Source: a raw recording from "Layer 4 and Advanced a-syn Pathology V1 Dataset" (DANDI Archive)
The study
Alpha-synuclein preformed fibrils, which seed Lewy-like aggregates, were injected into mouse primary visual cortex (V1), and neuronal calcium was imaged in living mice, in layer 4 at 3-6 months and in another line at a more advanced stage. The files do not say whether this mouse got fibrils or was a control.

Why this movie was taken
It is one of many runs collected to follow V1 activity, here 4 months after injection. It is a visual stimulation run labelled DG, read as drifting gratings; stimulus times are not stored. A live Scnn1a-Cre:GCaMP8s mouse is imaged by two-photon microscopy. GCaMP8s, mainly in layer 4 excitatory neurons, brightens when they fire; it does not label aggregates. Left: fluorescence, fixed contrast. Right: rise above baseline (dF/F against each pixel's 30th percentile in this clip), black 0% to white +134%; fine speckle is noise and embossed edges are tissue motion. The clip is a 59.6 s excerpt (raw frames 517-1116 of 1500, recorded at 10 Hz), four averaged per frame, about 0.4 s apart, rigidly aligned and smoothed. Scale is not recorded; the picture may be rotated or mirrored. It was not chosen for its content and may be uneventful.

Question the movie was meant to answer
Which cells in this field, if any, change in fluorescence during the run, when, and are any changes shared between cells?

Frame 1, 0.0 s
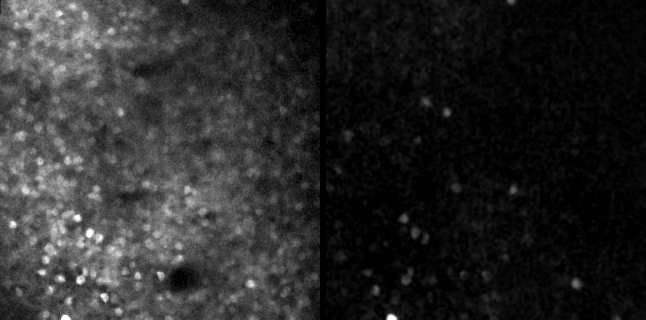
This is a horizontal slice through the visual cortex of a living mouse, where densely packed layer 4 excitatory neurons carry GCaMP8s. These cells receive visual input from the thalamus and pass it on through local recurrent circuits. When one spikes, calcium enters through voltage-gated channels, binds the sensor and brightens the soma, then is pumped out within about a second, so sustained brightness implies repeated firing. In healthy mouse V1, drifting gratings drive sparse subsets of neurons tuned to orientation and direction. The run asks which cells respond and whether they fire together; aggregates are not labelled and this mouse's treatment is unknown.

The excerpt opens mid-run, with the network sparsely active. Most somata sit near baseline, while one neuron at the field edge is far above its own, and a loose group on the same side of the large dark round profile, probably a blood vessel in cross-section, is modestly raised, including three near-neighbours. A few isolated cells elsewhere are also elevated. Some active somata look like rings, as expected when the sensor is kept out of the nucleus. Many cells bright in raw fluorescence show little rise, so their brightness probably reflects expression or resting calcium. One frame cannot show whether the raised cells share a stimulus or just happen to overlap.

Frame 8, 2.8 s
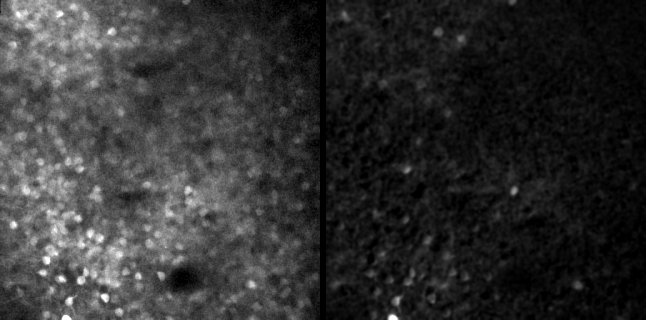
Layer 4 neurons are firing on separate schedules rather than as one population. The three near-neighbours raised at the start fade unevenly over about two seconds, as expected when firing slows and calcium is cleared. Meanwhile a mid-field neuron on the vessel's other flank dims by 0.8 s, then brightens again by 1.6 s and stays high, which suggests a fresh burst of spikes. The very active edge neuron stays far above baseline, so it is probably still firing repeatedly. The isolated cell beyond the vessel weakens late. These opposite trends argue against a single shared drive, although differently tuned cells following the gratings could look the same.

At 2.8 s several other somata appear raised, including a few far from the vessel and one beside the edge neuron. Embossed edges show that the tissue shifted at that moment, so some may have moved into focus rather than fired; the animal possibly moved. Their simultaneous appearance is not yet evidence of shared activity.

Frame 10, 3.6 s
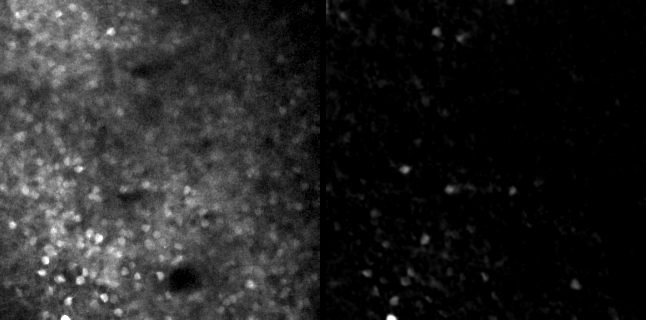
Layer 4 activity stays sparse, while the tissue between the cells dims. The mid-field neuron that re-brightened earlier fades by 3.2 s and stays lower, as expected if its burst ended and calcium is being cleared. Another soma peaks near 3.2 s, and one in the dense cluster climbs to 3.6 s, so the cells still peak at different times. The edge neuron stays very high. Several of the somata raised at 2.8 s persist, making real firing more plausible for them, although a lasting focus shift could do the same.

The diffuse signal falls across much of the field by 3.6 s, the most shared change so far. It probably mixes fewer calcium signals in out-of-focus axons and dendrites with a depth shift or changed light absorption by blood. A new spot and faint streak appear along a dark elongated profile, probably a vessel, so its border moving may explain them better than a neuron firing.

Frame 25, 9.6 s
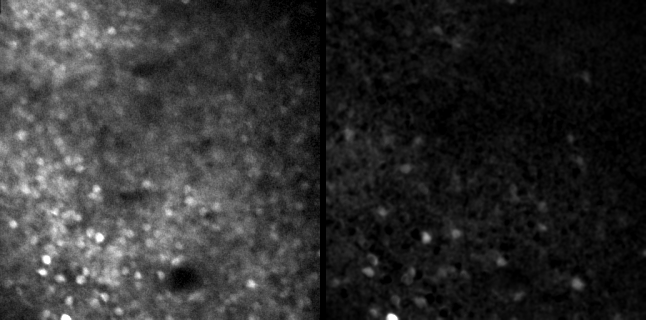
Layer 4 firing remains sparse and staggered, now dominated by a sustained response in one neuron. The cluster soma that was climbing at 3.6 s eases slightly, then brightens sharply between 5.6 and 6.4 s, stays near its peak to 7.6 s and then holds at roughly two-thirds of that through 9.6 s. GCaMP8s would decay faster than that after a single burst, so this cell is probably still spiking. Two neurons lower in the cluster rise together from 6.8 s and peak at 7.6 s, a possible shared input, although slight tissue movement at those moments is a caution. The isolated cell near the far, upper edge, high until 6.4 s, fades toward baseline. The edge neuron stays very bright throughout. These offset time courses could reflect different grating preferences, but without stimulus times that is a guess.

At 9.6 s the tissue between cells brightens while many somata become dark holes in the rise above baseline. A shared rise in axonal and dendritic calcium could contribute, but the softer cell outlines favour a focus shift.

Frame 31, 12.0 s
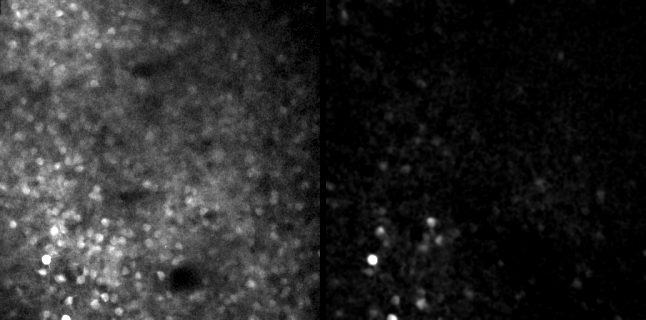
Layer 4 activity now passes from one set of neurons to another. The cluster neuron that dominated the previous seconds holds its calcium until 10.4 s, then drops close to its surroundings by 11.2 s, as expected when spiking stops and calcium is pumped out. A neighbour and the isolated neuron on the vessel's far side also decline. As they fade, a different cluster neuron appears as a ring at 10.8 s and jumps to the display ceiling by 11.2 s, staying there through 12.0 s, which suggests a strong, sustained burst. Two somata several cell widths away, beside the fading neuron, rise with it and peak at 11.6 s, and a third close to the bursting cell is brightest by 12.0 s.

This partly shared switch is a hint of common input, perhaps a new grating favouring differently tuned cells, though stimulus times are missing. Tissue motion marks 11.2 to 11.6 s, but the new cells remain bright at 12.0 s once the embossing subsides, favouring real firing.

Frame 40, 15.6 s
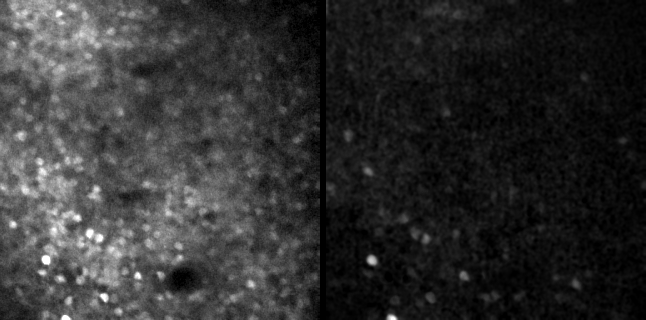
Layer 4 activity breaks up again as the cells recruited together around 11 to 12 s switch off at different rates. The neuron that hit the display ceiling at 11.2 s stays very bright to 14.4 s and eases only by 15.2 s. Four seconds outlasts GCaMP8s decay after a single burst, so it probably kept spiking. Its early companions fade over about two seconds, so any shared input gave these cells responses of different duration.

Meanwhile the cluster neuron that had dominated from 6.4 to 10.4 s rises again by 12.8 s and remains moderately raised through 15.6 s, so it probably resumes firing at a lower rate; a soma touching it joins by 15.2 s. Three somata between the cluster and the vessel rise by 12.8 s and weaken by 13.6 to 14.4 s; the one nearest the vessel recovers by 15.6 s, suggesting renewed firing. Two cells away from the cluster stand out by 14.4 s and persist, as does one beyond the vessel. This partial replacement could follow a grating change, but internal dynamics could do the same. The edge neuron stays bright.

The diffuse lift at 15.6 s is only one frame old, so it is not yet evidence of network-wide firing.

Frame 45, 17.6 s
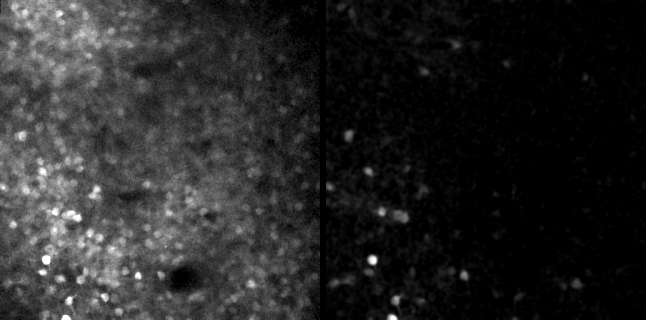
Layer 4 neurons keep trading places, and one resumes strong firing. The cluster neuron that was easing at 15.2 s brightens again at 16.0 s and stays near the display ceiling from 16.4 s, so it probably launched a second train of spikes before its calcium had cleared. An isolated neuron farther up the same side also strengthens by 16.4 s, then eases by 17.6 s, while the pair nearer the middle of the cluster sinks toward baseline. The soma beside the vessel peaks near 16.8 s.

A small soma between these cells rises gradually from 16.0 s, and at 17.2 s an elongated patch lights up beside it, probably two touching somata, one of them already modestly active. This close timing could reflect shared local input. Slight tissue movement at 17.2 s is a caution, but both remain bright at 17.6 s. Two other somata brighten only then, too late to judge.

The diffuse lift at 15.6 s is gone by 16.4 s while these neurons stay active, so it was not the start of sustained network-wide firing.

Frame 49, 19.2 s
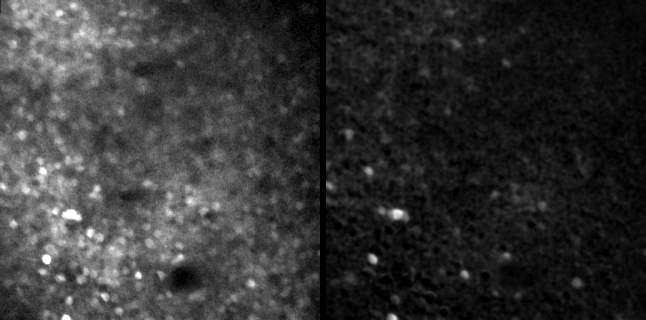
Layer 4's strongest cluster response passes from one neuron to another through overlapping gradual changes. The neuron that had restarted at 16 s loses much of its calcium signal between 17.6 and 18.4 s but stays clearly raised, so its firing has probably slowed rather than stopped. Meanwhile the touching pair brightens step by step to 19.2 s. Most of this rise is in the member nearer the small adjacent soma, so that neuron is probably still adding spikes faster than calcium is cleared. The small soma itself fades, which weakens the idea that shared local input keeps all three active.

A soma bordering the vessel emerges by 18.4 s and persists from 18.8 s, while the edge neuron stays bright. From 18.8 s the tissue between cells lifts broadly and many somata become dark holes by 19.2 s. As at 9.6 s, this could mix axonal and dendritic calcium with a focus shift, so the vessel-border cell is less certain than the pair, whose rise began earlier.

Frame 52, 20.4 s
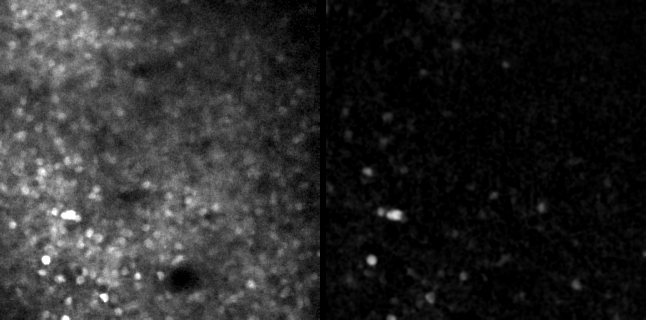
Layer 4 returns to a sparse pattern, with a few neurons keeping up strong firing while the surrounding diffuse signal drops away. Firing spreads along a row of touching neurons: the member that was active first, farthest from the small adjacent soma, sinks to a dim shoulder by 20.4 s, the middle one stays bright, and a third, nearest the small soma, jumps between 18.8 and 19.6 s. The bright shape therefore keeps its size while its members change, and the new pair outlasts the tissue lift, supporting sustained spiking. The small soma beside them stays steadily raised, so some shared local input remains possible. The other strong cluster neuron stays well above baseline, while the edge neuron slides to less than half its display ceiling.

Farther up the same side, several neighbouring somata become modestly raised: one at the outer side by 19.6 s, two farther inward more clearly by 20.0 s. The outer ones soon weaken, while the inner ones last slightly longer, which could be brief, partly shared input. A lower soma appears as a ring at 20.0 s and fills in by 20.4 s, probably beginning to fire.

The vessel-border cell fades with the diffuse lift, so its earlier appearance now looks more like a focus shift than a sustained response.

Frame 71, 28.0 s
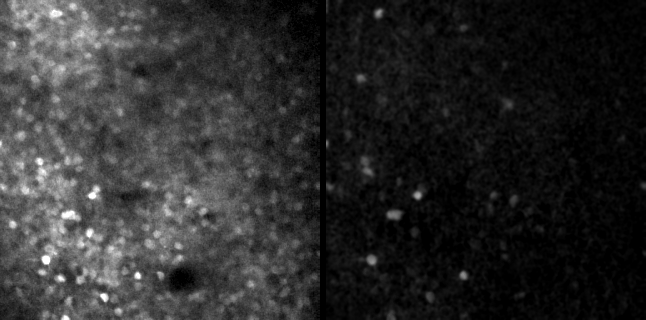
Layer 4 shifts its activity to a new set of neurons while older responses rise and fall unevenly. The edge neuron, bright since the start, falls close to baseline by 22.8 s, so its long bout of firing has largely ended, and it is only weakly raised afterwards. The first touching pair also loses about half its calcium signal by 22.8 s, but rebuilds to 25.2 s before easing again, so it probably resumes firing; the small soma beside it fades by 24.0 s. Between 24.4 and 25.6 s, two other adjoining neurons near the dark elongated profile brighten together. The stronger stays high to 28.0 s while its partner fades, as might happen if shared input drives them for different durations. A soma below them peaks near 26.8 s, when another nearer the round vessel is also bright. The other strong cluster neuron sinks until it is lost against its surroundings at 27.2 s, then returns abruptly by 28.0 s, suggesting a new burst.

At 22.8 s diffuse fluorescence falls by about 14% across the whole field, then recovers, while quiet somata keep their pattern and nearly all their contrast. A focus shift or blood absorption should alter the cells as well, so fewer calcium signals in axons and dendrites are the likelier cause; such field-wide coherence is known for V1 neuropil in layer 2/3 (PMC5519560). It does not show that the somata fell silent together.

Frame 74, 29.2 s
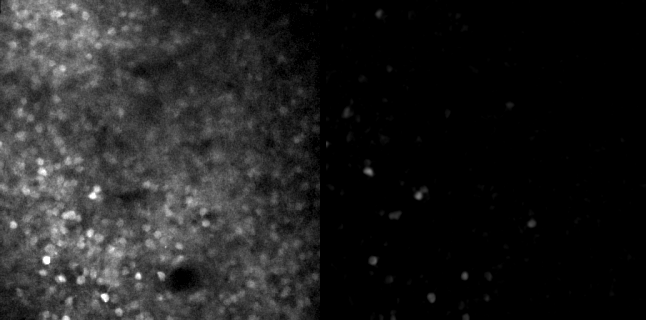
Layer 4 keeps a few neurons active while the diffuse signal between cells falls steadily from 28.0 to 29.2 s. A soma on the far side of the round vessel rises against that decline, standing out by 28.8 s, so added calcium from spiking is likely. A neuron near the lower edge, raised since earlier, holds its signal through the dip rather than fading with it. In a neighbouring pair within the cluster, one neuron holds or strengthens its signal as the other fades, so even adjacent cells appear to be driven differently.

Of the two neurons near the elongated vessel, the stronger eases while its faded partner becomes distinct again, probably from a few new spikes. The touching pair and the two isolated cells farther up weaken, but some of that loss may belong to the shared dimming. The dip takes about 13% of the diffuse signal and a smaller share of the quiet somata's contrast, without sharpening or rearranging them, so a focus shift is not needed: quieter axons and dendrites, perhaps with some blood absorption, could produce it.

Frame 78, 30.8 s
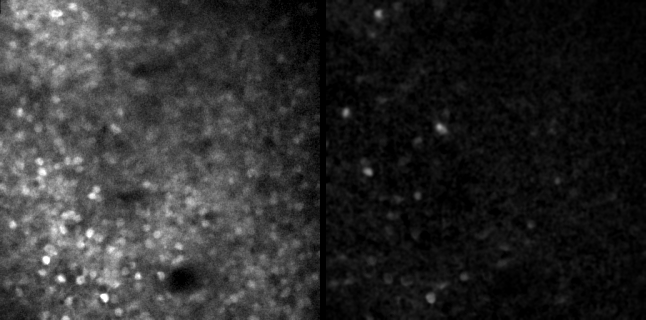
Layer 4 now recruits two well-separated neurons while much of the previous active set quiets. A soma above the elongated vessel emerges at 30.0 s and brightens through 30.8 s, so it is probably adding spikes faster than calcium is cleared; its faint neighbour, already visible at 29.6 s, does not follow. The isolated cell toward the field edge becomes clearly stronger at 30.4 s and stays high. This overlap could reflect common input, but it is only one pairing.

The stronger neuron beside the elongated vessel declines and its partner disappears, while the soma beyond the round vessel drops by 30.0 s. One member of the touching pair barely changes, suggesting continued firing.

Diffuse fluorescence recovers abruptly between 29.6 and 30.0 s, but the quiet somata keep the same pattern across the step. That weakens a focus shift as the cause and leaves renewed axonal and dendritic calcium, or a blood-flow change, as better candidates. The new soma's continued rise after the background levels off favours firing.

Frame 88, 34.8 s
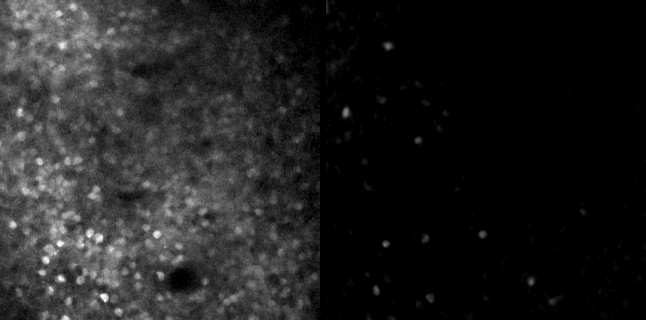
Layer 4 hands activity to a neuron just above the round vessel as the pair recruited near 30 s lets go. The soma above the elongated vessel loses most of its calcium signal by 31.6 s, so its burst was brief, while its faint neighbour stays raised and becomes clearer by 34.0 s. The touching pair fades more gradually, probably as its last active member stops firing.

The new neuron stands out at 32.0 s, peaks near 32.8 s and remains clear through 34.8 s, suggesting repeated spikes. A cell closer to the vessel rises with it but fades sooner. Tissue motion at 31.6 s makes their exact onset uncertain.

The isolated neuron toward the field edge falls near baseline by 33.6 s, then brightens at 34.0 s as another farther up appears; both persist, so they may share input. At 34.8 s several somata stay bright while the diffuse signal collapses. The pattern of quiet cells hardly changes, so quieter axons and dendrites or a blood-flow change fit at least as well as a focus shift, and the active somata rule out network silence.

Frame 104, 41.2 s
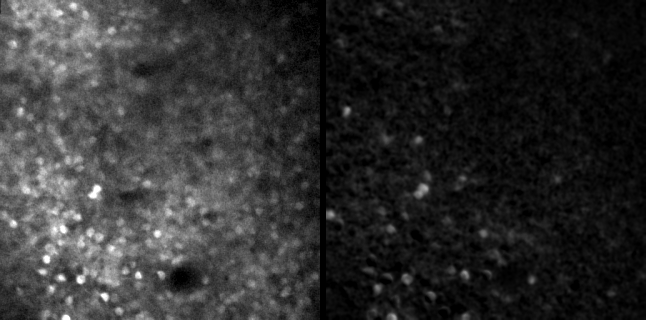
Layer 4 shifts its strongest firing from the neuron just above the round vessel to a touching pair beside the elongated vessel. The round-vessel neuron had eased by 34.8 s but brightens sharply by 35.6 s and stays high at 36.8 s, so it probably fired a second burst; it then declines by 38.0 s yet remains raised. A soma at the elongated vessel's other end brightens alongside it and weakens sooner, which could reflect brief common input.

The pair emerges by 36.8 s and persists to 41.2 s. These are the same two neurons that fired together from about 25 s, but their roles have swapped: the weaker partner then now dominates, holding its signal through the diffuse dip at 38.0 s, and the formerly stronger one catches up only by 41.2 s. Neighbours that can be co-recruited are therefore still driven with different strength and timing. Elsewhere, one cluster soma peaks near 39.2 s, and the cell beyond the round vessel near 40.0 s. The isolated neuron toward the field edge dims and recovers, whereas the cell farther up fades by 36.8 s, weakening the idea of sustained shared input.

Embossing at 41.2 s makes the newly raised cluster somata uncertain.

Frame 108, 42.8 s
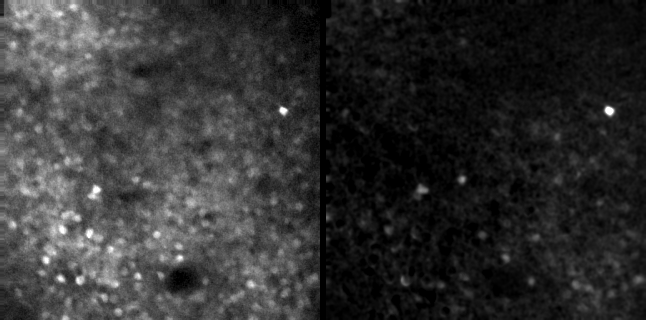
A previously quiet layer 4 neuron on the sparsely active side of the field fires a strong burst, now the largest response in view. It is barely distinguishable from its surroundings at 41.2 s, rises clearly by 41.6 s and sits at the display ceiling from 42.0 to 42.8 s. Its low resting signal and fast climb fit many spikes in quick succession, and its brightness in raw fluorescence shows that the response is not just a small baseline inflating the ratio.

The soma at the elongated vessel's other end also strengthens by 42.0 to 42.4 s, and a smaller one just above the round vessel appears at 42.4 s and persists. Their staggered onsets give only weak support for common input. The touching pair eases unevenly, one member more than the other, while the isolated neuron toward the field edge fades by 42.0 s.

Most of the cluster somata raised at 41.2 s vanish once the embossing passes, so tissue motion probably explains them.

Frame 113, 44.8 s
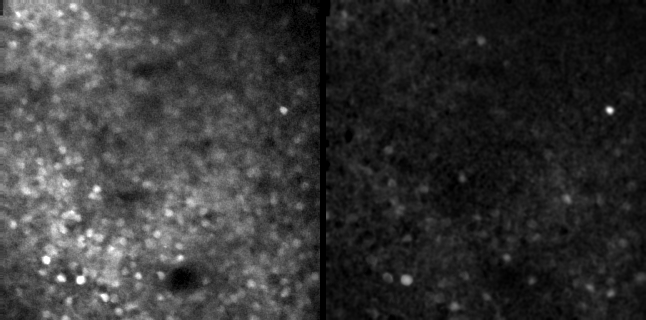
A neuron in the cluster beside the round vessel takes over as layer 4's strongest new responder while the earlier burst winds down. Its soma shows only a partial rim at 42.8 s, rises clearly by 43.2 s and nears the display ceiling at 43.6 to 44.0 s, then falls by 44.8 s, as expected when a short spike train ends and calcium is cleared. A thin process leading from the soma brightens with it and fades as the soma declines. It is probably a dendrite lying in the imaging plane, where back-propagating spikes can open calcium channels, which makes real firing more convincing than tissue motion at 43.6 s.

The neuron that burst at 42 s dims in raw fluorescence but remains far above baseline, so its firing has probably slowed. The touching pair fades unevenly, and the small soma above the round vessel peaks at 43.2 s before weakening. At 44.8 s the diffuse signal lifts across the field without blurring the quiet cells, so a shared rise in axonal and dendritic calcium is at least as plausible as a focus shift; the faint somata appearing only then remain uncertain.

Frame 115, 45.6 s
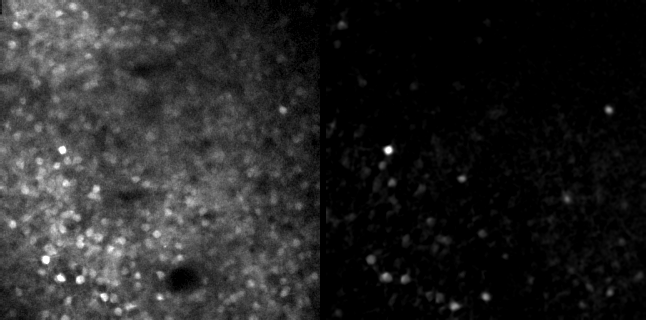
A neuron at the upper margin of the cluster fires a strong burst and becomes layer 4's largest response. Its soma is only slightly raised at 44.8 s, reaches the display ceiling by 45.2 s and stays there at 45.6 s. It brightens equally clearly in raw fluorescence, so rapid calcium entry during several closely spaced spikes is more likely than a focus change alone. Two smaller somata just below it are also modestly raised, but they do not share its jump.

The previous leading cluster neuron keeps declining as its immediate neighbour fills in from a faint ring, another case of adjacent cells firing at different times. The cell that burst at 42 s dims too, probably as its spiking slows or stops. Diffuse fluorescence collapses by 45.6 s while the quiet somata lose much less contrast, as expected if axonal and dendritic calcium fell after the lift at 44.8 s. Slight tissue movement at 45.2 s still makes several weak new somata uncertain, although one near the lower edge persists from 44.8 s and strengthens.

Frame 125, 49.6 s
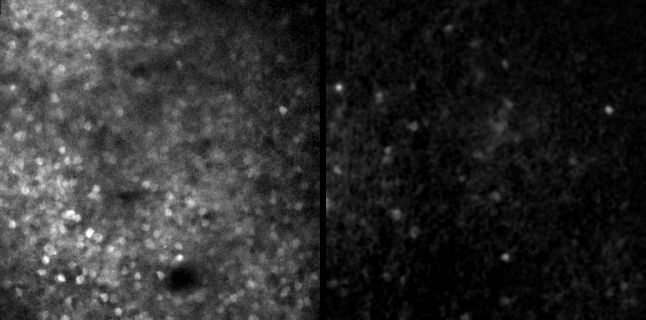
Layer 4's largest burst winds down gradually while two distant neurons become the leading responders. The neuron at the cluster's upper margin leaves the display ceiling by 46.4 s and falls step by step until only modestly raised at 49.6 s. That four-second decline is slower than GCaMP8s clearance alone, so its firing probably tapered rather than stopping at once.

The neuron that burst at 42 s strengthens again from 46.4 to 47.6 s, then eases, suggesting a second spike train. A soma bordering the round vessel appears at 46.4 s, peaks near 47.6 s and weakens by 49.6 s. Their overlap allows common input, but the one above the elongated vessel peaks earlier, near 46.8 s, and fades. The lower cluster cells also quiet, mostly by 48.4 s.

By 49.6 s a neuron near the field edge, farther up than the isolated cell followed earlier and not seen active before, brightens sharply after a faint start at 48.4 s, so a new cell joins rather than an old one resuming. The spreading diffuse lift makes weaker late somata less certain.

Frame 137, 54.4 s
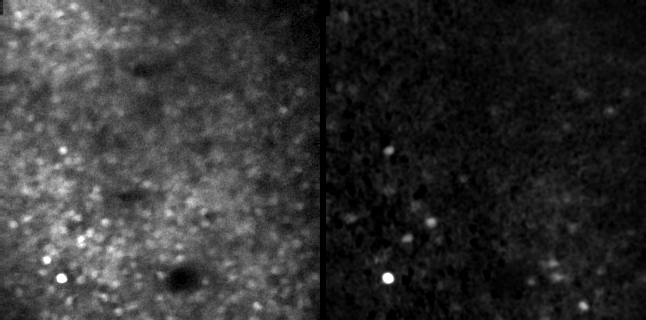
Layer 4 switches partners again: a neuron in the lower cluster fires the strongest burst as several earlier responders wind down. Its soma is near baseline at 52.0 s, hits the display ceiling by 52.8 s and stays there to 54.4 s. It brightens strikingly in raw fluorescence too, so sustained rapid spiking is likely. A faint streak beside it at 52.8 s may be a dendrite.

Before this, the soma bordering the round vessel recovers by 50.4 s, and a cluster cell and a nearby touching pair become clearer by 51.2 s. Between 52.0 and 53.6 s most of these fade, along with the neuron that burst at 42 s and the edge-side cell that rose near 49 s. This partly shared handover could follow a grating change, but that remains a guess.

The neuron at the cluster's upper margin, which burst at 45.2 s, brightens again by 53.6 s and persists, so it is probably starting a second bout of firing. Dark holes and blurred outlines at 54.4 s suggest a focus shift, leaving the other new somata uncertain.

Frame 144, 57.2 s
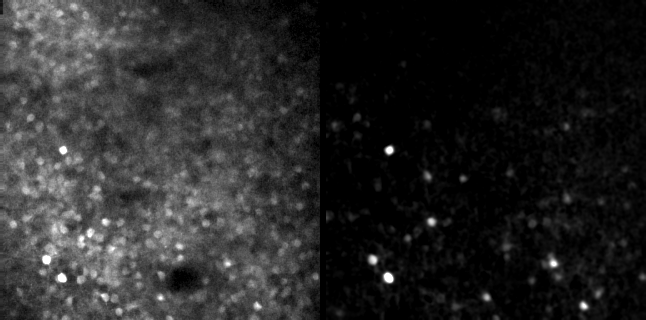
Layer 4 recruits many well-separated neurons at nearly the same time, while the lower cluster neuron keeps up its burst. About a dozen of 56 measured somata start rising within 1.2 s around 54.8 s, when randomly shifted timing typically gives a maximum near seven, so chance overlap alone is an unlikely explanation. The lower cluster neuron stays at or near the display ceiling through 57.2 s, so its spiking probably continues. The upper-margin neuron, which burst at 45.2 s, returns to the ceiling by 55.2 s and holds. The lower neuron's close neighbour, the cell that fired strongly from 11.2 s and again from 16 s, rises by 55.2 s, sags at 56.0 to 56.4 s and recovers. Beyond the round vessel, one of two adjoining somata jumps by 54.8 s and holds, while its partner peaks at 55.6 s and fades. A soma below the vessel also peaks at 55.6 s.

Common input, perhaps a preferred grating or a change in arousal, is plausible. However, blur and dark holes at 54.4 and 56.0 s show that the tissue shifts during this recruitment, which may exaggerate weaker somata and explain the neighbour's sag. The main responders outlast the worst blur and remain bright as the diffuse signal falls by 57.2 s, favouring real firing.

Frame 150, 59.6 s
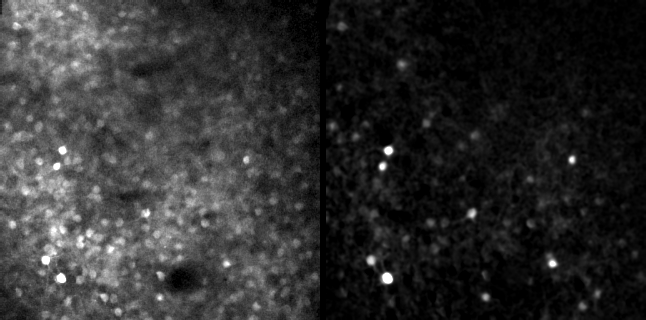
Layer 4 ends the excerpt by recruiting three separated neurons while two long bursts continue. A neuron next to the bright upper soma is faint at 58.0 s, clear by 58.8 s and very bright from 59.2 s. One on the sparsely active side emerges at 58.8 s and strengthens, and another near the elongated vessel climbs to 59.6 s with a thin process, probably a dendrite, leading from it. Diffuse signal lifts at 58.8 s, perhaps from another focus shift, but their continued rise favours spiking. Their overlap could reflect common input.

The lower cluster neuron has stayed near the ceiling for almost seven seconds, so it is probably still firing. Its neighbour's dip and partial rebound follow the diffuse signal, so renewed spiking is uncertain there. A cluster soma and one near the lower edge fade.

Across the minute, firing stays sparse and mostly staggered, with occasional small co-active groups. Without stimulus times or treatment, neither grating tuning nor an alpha-synuclein effect can be inferred.

